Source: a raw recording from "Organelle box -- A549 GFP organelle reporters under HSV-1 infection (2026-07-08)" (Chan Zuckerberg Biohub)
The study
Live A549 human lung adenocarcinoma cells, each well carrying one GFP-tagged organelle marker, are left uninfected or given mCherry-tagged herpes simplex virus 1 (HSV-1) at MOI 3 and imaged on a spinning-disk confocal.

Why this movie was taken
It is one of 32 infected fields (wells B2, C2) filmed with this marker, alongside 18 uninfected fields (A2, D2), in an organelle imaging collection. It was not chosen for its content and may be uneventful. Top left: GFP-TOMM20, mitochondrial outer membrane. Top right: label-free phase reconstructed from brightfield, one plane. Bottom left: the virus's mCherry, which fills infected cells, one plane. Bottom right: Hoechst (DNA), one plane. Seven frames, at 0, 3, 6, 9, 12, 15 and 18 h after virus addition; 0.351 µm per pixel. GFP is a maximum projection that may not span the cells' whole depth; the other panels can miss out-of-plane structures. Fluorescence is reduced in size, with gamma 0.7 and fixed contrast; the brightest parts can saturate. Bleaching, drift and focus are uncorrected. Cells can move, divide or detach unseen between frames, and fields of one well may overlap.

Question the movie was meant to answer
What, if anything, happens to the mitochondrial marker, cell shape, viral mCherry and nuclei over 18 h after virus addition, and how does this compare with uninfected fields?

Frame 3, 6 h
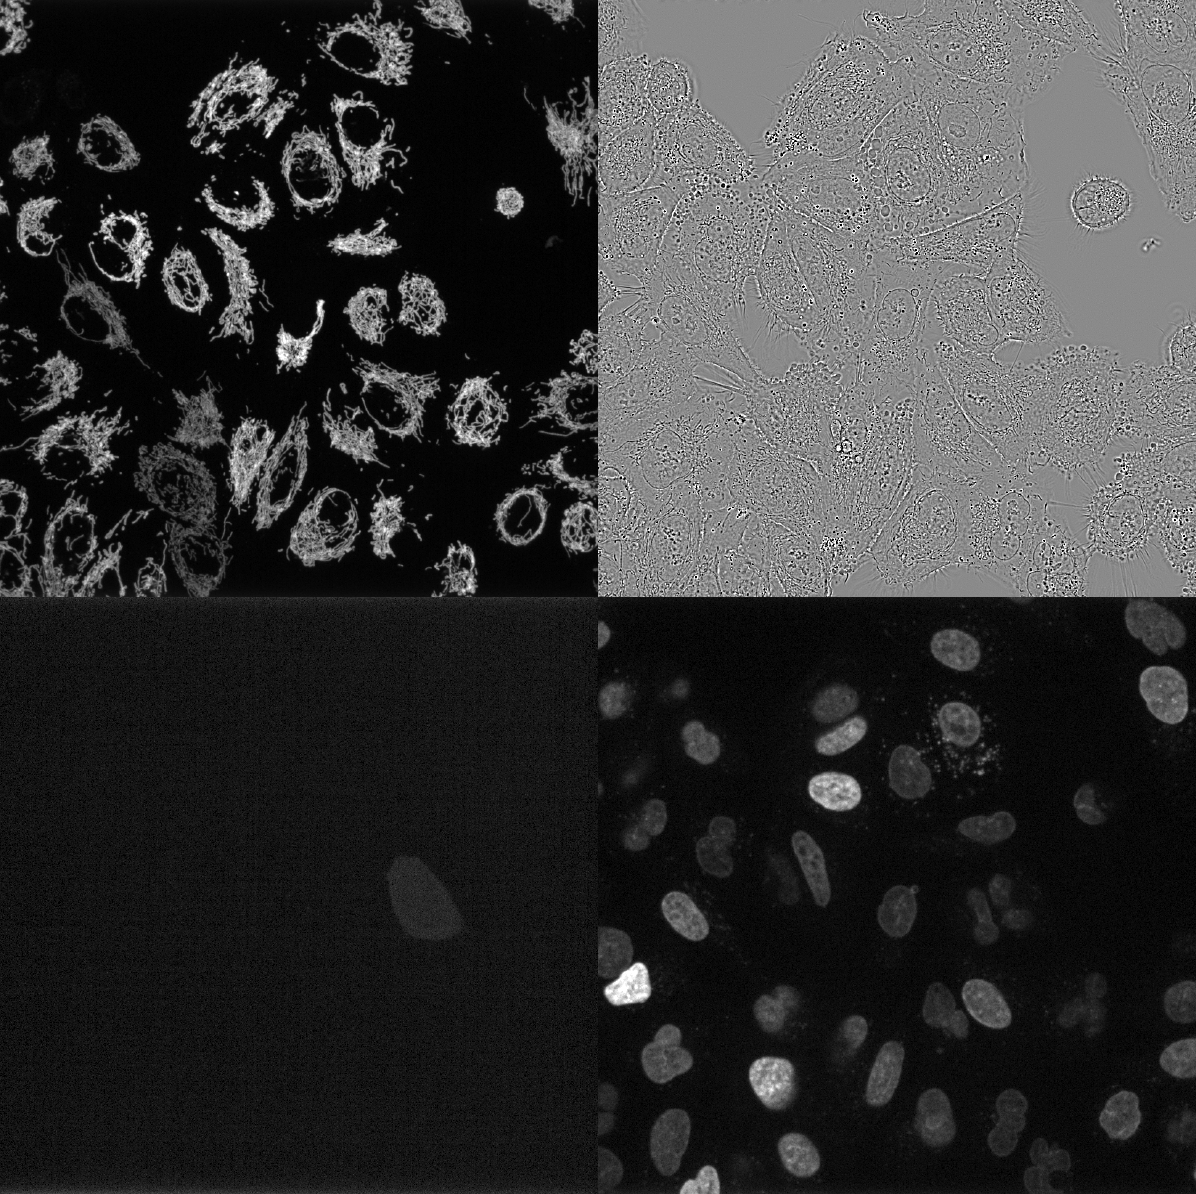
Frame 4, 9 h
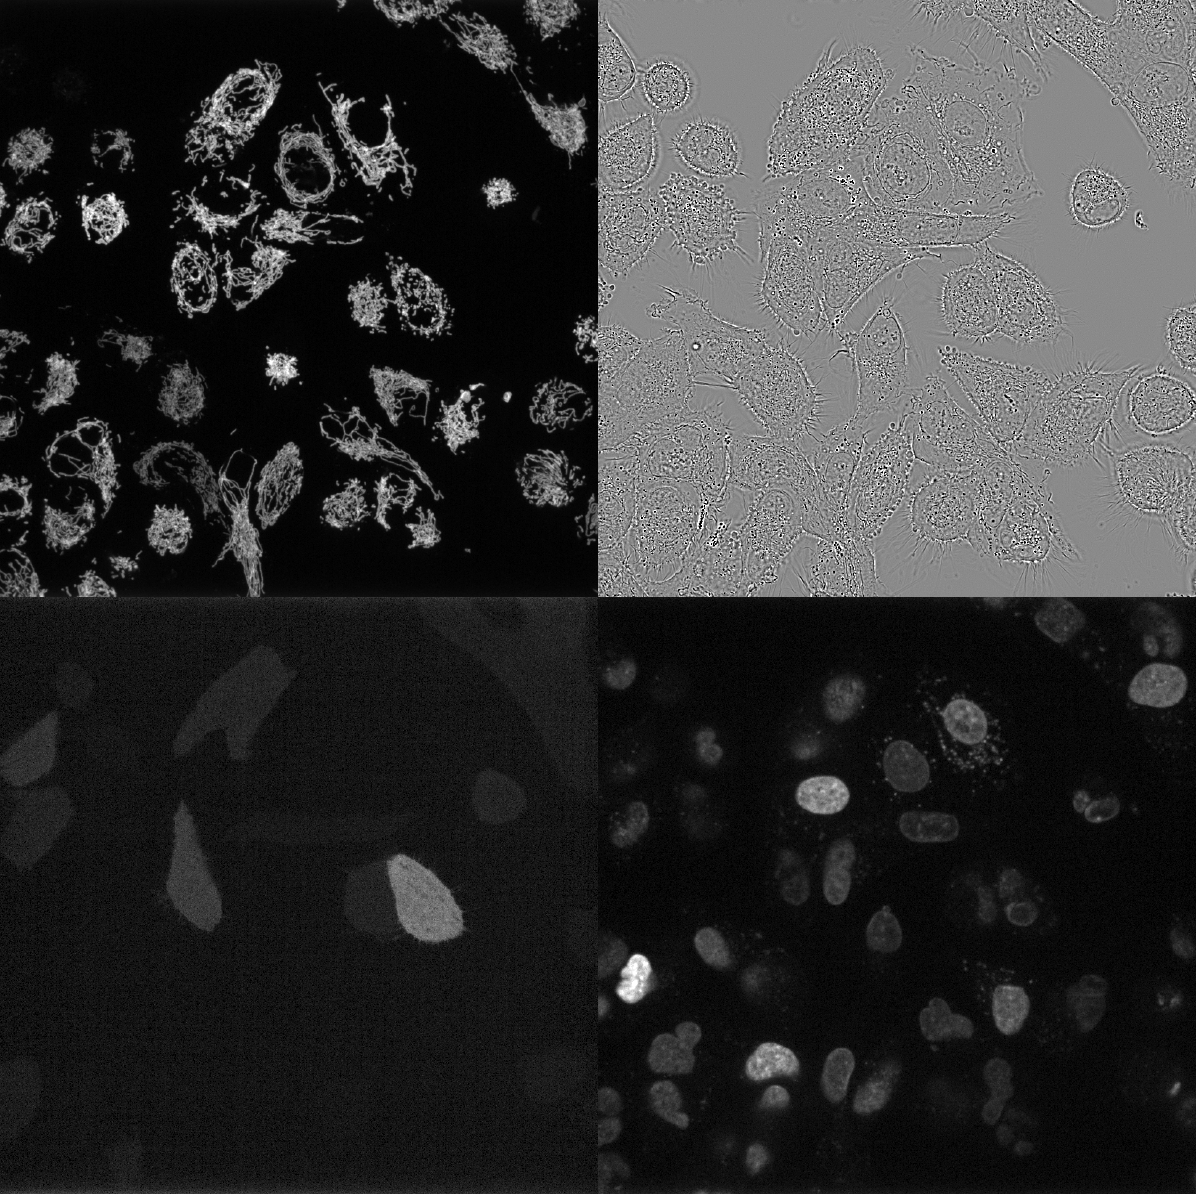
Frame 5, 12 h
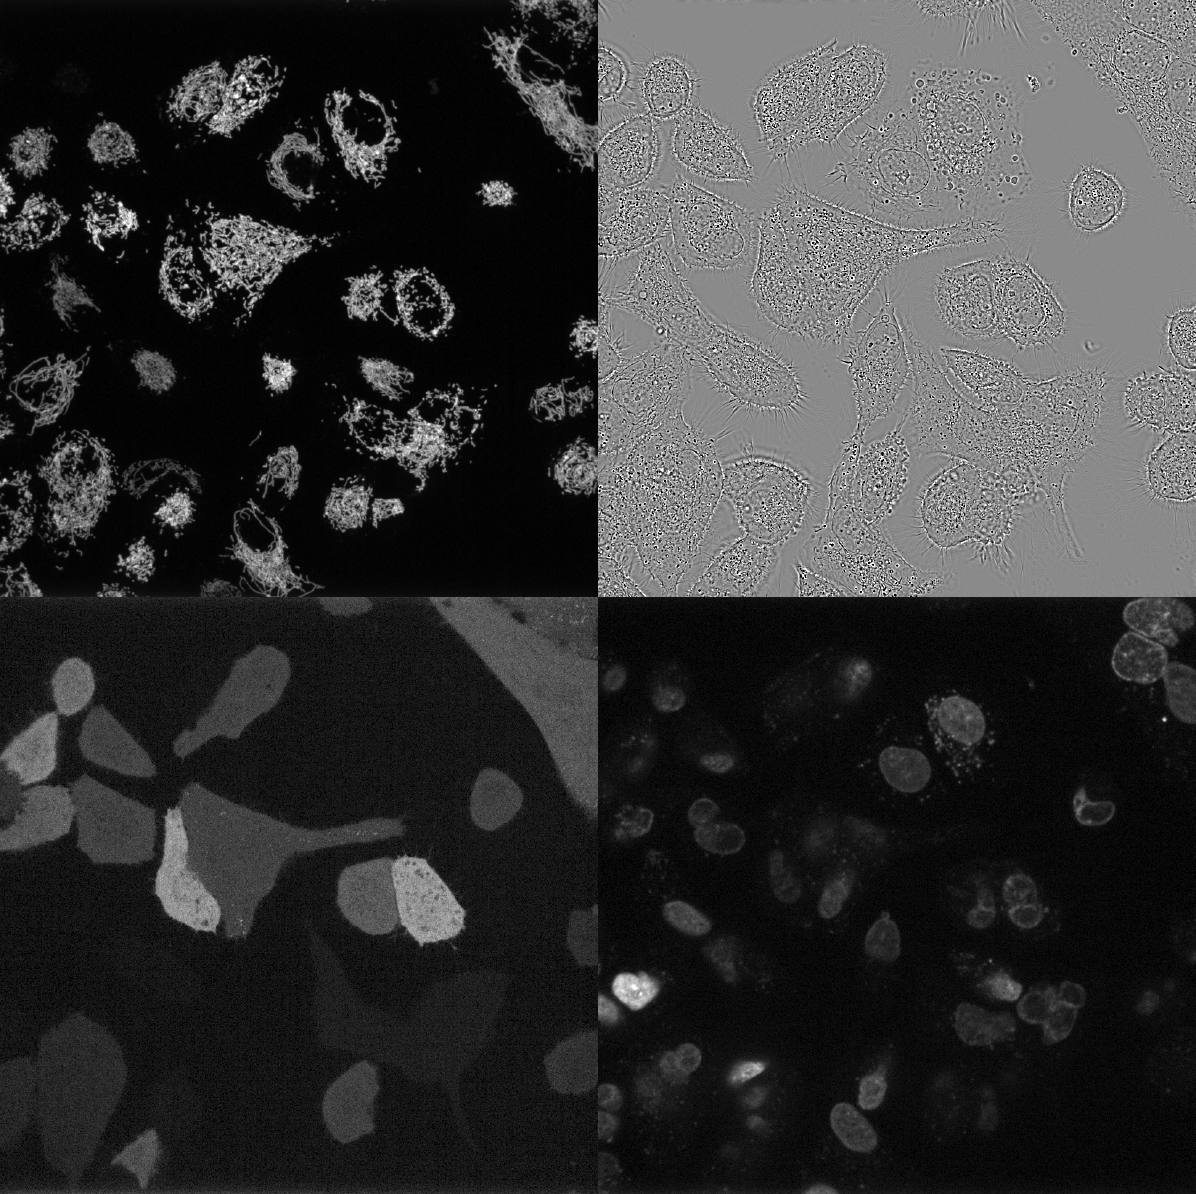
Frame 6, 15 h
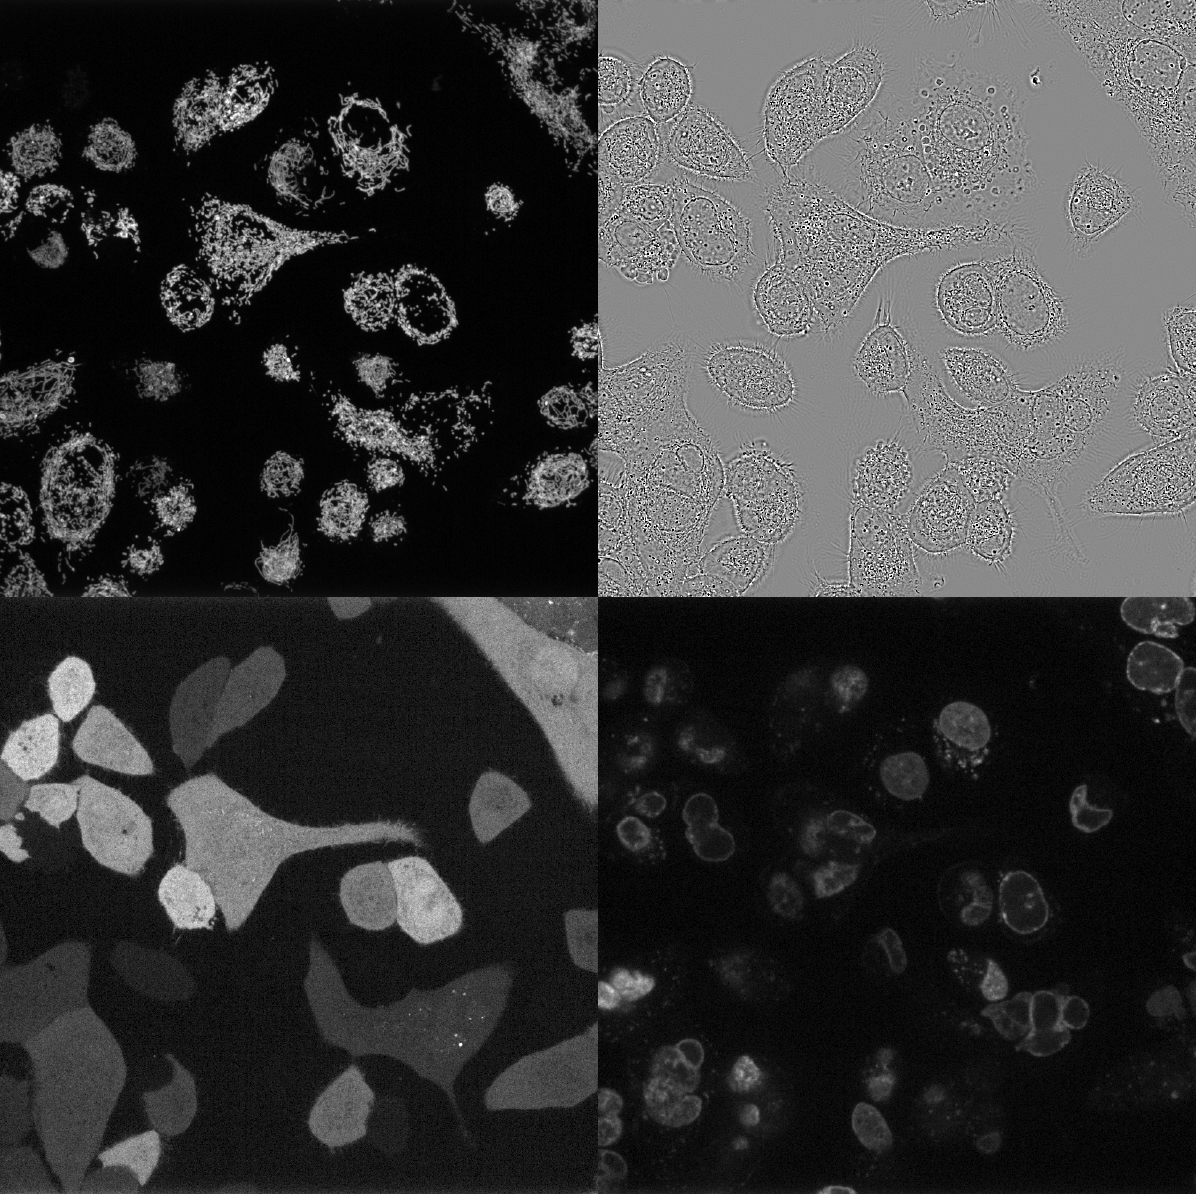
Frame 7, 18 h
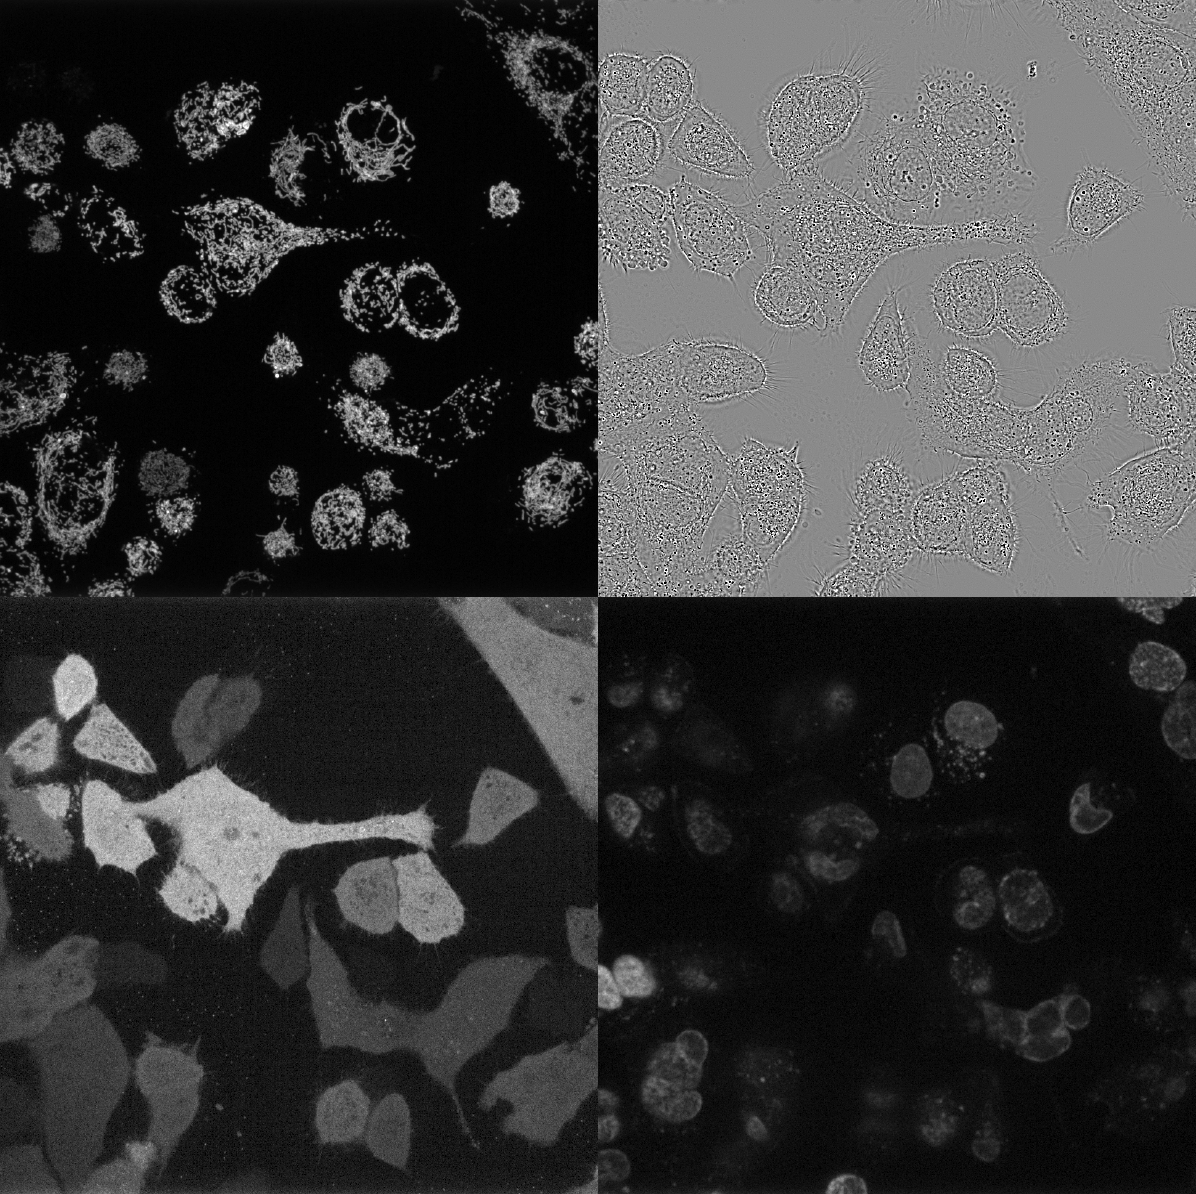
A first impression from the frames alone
Two touching infected cells keep a sharp reporter step for about 9 h while nearby cells appear to fuse. Seen: the pair shares a long straight contact from 9 to 18 h, and the brightness step at the interface stays sharp, so soluble mCherry is not exchanged. Elsewhere a clear gap between the broad body and its neighbour is replaced by a continuous bright bridge within one 3 h interval. Known: HSV-1 fusion needs gB, gD and gH/gL at the surface plus receptor on the partner, and infected cells can lose surface receptor. Inference: infection of both partners before contact matures may block fusion, or the pair may be sisters with receptor already lost. Prolonged contact between strongly expressing cells is therefore not enough for fusion.

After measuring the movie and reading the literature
Touching herpes-infected cells mostly keep their contents separate
Two touching herpes-infected cells kept different amounts of a red viral reporter for nine hours, so they had not openly joined, and most touching infected pairs in four fields did the same, but a few nearby cells, including two strongly red ones, did appear to merge.

What cannot be tested comes first: there is no bleaching, membrane label, mCherry z-stack or surface staining, and frames are 3 h apart. So separation or mixing of reporter can be judged, but not its cause.

The pair. HSV-1 has a fusion machine, yet infected cells rarely fuse (PMC5962101). Here the first reporter-positive cell and its left partner were side by side before the partner had visible mCherry. Their ratio was 0.10, 0.45, 0.52 and 0.54 at 9, 12, 15 and 18 h, without saturation, with a step 2-3 pixels wide at 9-15 h. An open pore should mix soluble protein within minutes (inference), so this one pair lacked an open connection in 4 of 4 frames. Against this, the ratio narrowed early, which later expression explains most simply but a slow leak could mimic, and the 18 h seam is marginal (0.16; null maximum 0.15-0.16).

How common. In four infected fields, 122 of 180 touching pair-intervals kept a step. Of 24 automatic merge calls, all viewed, 22 were not fusions and 2 in B_2_12 are candidates. Four hand-placed pairs kept a step from 9 to 18 h, two narrowing to about 1.2. Uninfected fields lack mCherry and contain multinucleated cells from the start.

The claimed fusion. The bridge to the broad body's left neighbour appears between 15 and 18 h, but the cells were already near-equal in brightness (424 vs 367), so mixing is unreadable. It has no mitochondria, and no seam on three lines, which favours fusion more than I first thought. I leave it undecided.

Better candidates. The broad body was three cells at 9 h, one holding reporter (37; others 25-27, background 26). By 12 h it was one body with reporter throughout, and at 15 h three nuclei are clear. Displacement between frames is the main rival. The round cell touching it kept a step to 15 h and a seam at 18 h (depth 0.27, null maximum 0.19), although the tracker called it merged and its brightness converged. In B_2_12, two strongly positive cells (431 and about 280) became one outline at 492 and about 432 by 18 h, though phase and mitochondria still suggest two parts. That candidate weakens the idea that fusion is confined to early, weakly expressing partners.

Conclusion. Long contact between expressing cells did not produce open fusion in this pair, as is expected for HSV-1. Receptor loss is documented elsewhere and untested here; the stated order, infection before contact, is probably reversed for this pair. The record mentions none of this.

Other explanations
(1) Receptor loss or gD interference in both partners blocks fusion: known biology, nothing measured here, ~15% as main cause. The B_2_12 candidate (two strong expressers) counts against it as a sufficient rule. (2) Overlap in z without true contact: ~6%; mCherry is one plane, phase borders abut. (3) Slow exchange through a tiny or transient pore: ~6%; early narrowing fits it, the plateau and independent expression fit better. (4) Display or saturation artefact: <2%. (5) Left bridge: fusion ~50%, lamella touching or overlapping an intact cell ~50%; absence of a seam favours fusion, absence of mitochondria and equal prior brightness leave it open. (6) Broad body: cells overlapped or displaced between frames, ~20%. (7) B_2_12 15-18 h: equal expression plus overlap instead of fusion, ~35%; phase still shows a rounded lobe at the right nucleus and mitochondria remain in two groups.

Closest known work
Nearest: PMC5962101 (passages opened): states cell fusion rarely occurs in HSV-1 infections; wild-type-infected cells form syncytia with salubrinal, more at higher MOI, suggesting infected cells prefer infected partners. Same: infected neighbours usually unfused. Differs: Vero and other cells, fixed or flow assays, no live pair followed. Left as new: only a live single-pair illustration in A549. PMC12499918 (passages opened): gK mutants form syncytia collectively at high MOI; superinfection exclusion depends on receptor downregulation and is somewhat independent of syncytia; mutants and Vero plaques. PMC4810564 (passages opened): most infected cells exclude a second virus by 2 h; concerns virion entry, not cell-cell fusion; cites Stiles 2008 on nectin-1 (not opened). PMC8472851 (passages opened): review of glycoprotein control of fusion. PMC10892784, PMC2453120: search listing only, hyperfusogenic strains.

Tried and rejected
Saturation: none. First seam test is invalid: the free path ran outside the cells; replaced by a confined band. Averaged phase profile across the bridge: inconclusive. First bridge-profile dip was at the bridge edge, not on a mid-bridge path. Erf edge fits unstable in some rows at 15 and 18 h, replaced by aligned profiles. Automatic merge calls as a fusion rate: rejected, 22 of 24 not fusion on viewing. My earlier view that merges I had viewed were all false is withdrawn: 2 of 24 are candidates. Sister-cell origin: nuclei already separate at 0 h, untestable. Artefact check: mCherry is a single plane, so projection cannot make the step, but overlap, thickness or focus can alter levels; the GFP projection can make separate mitochondrial groups look joined; 3 h sampling hides displacement; gamma compresses bright differences, so it would hide rather than create a step.

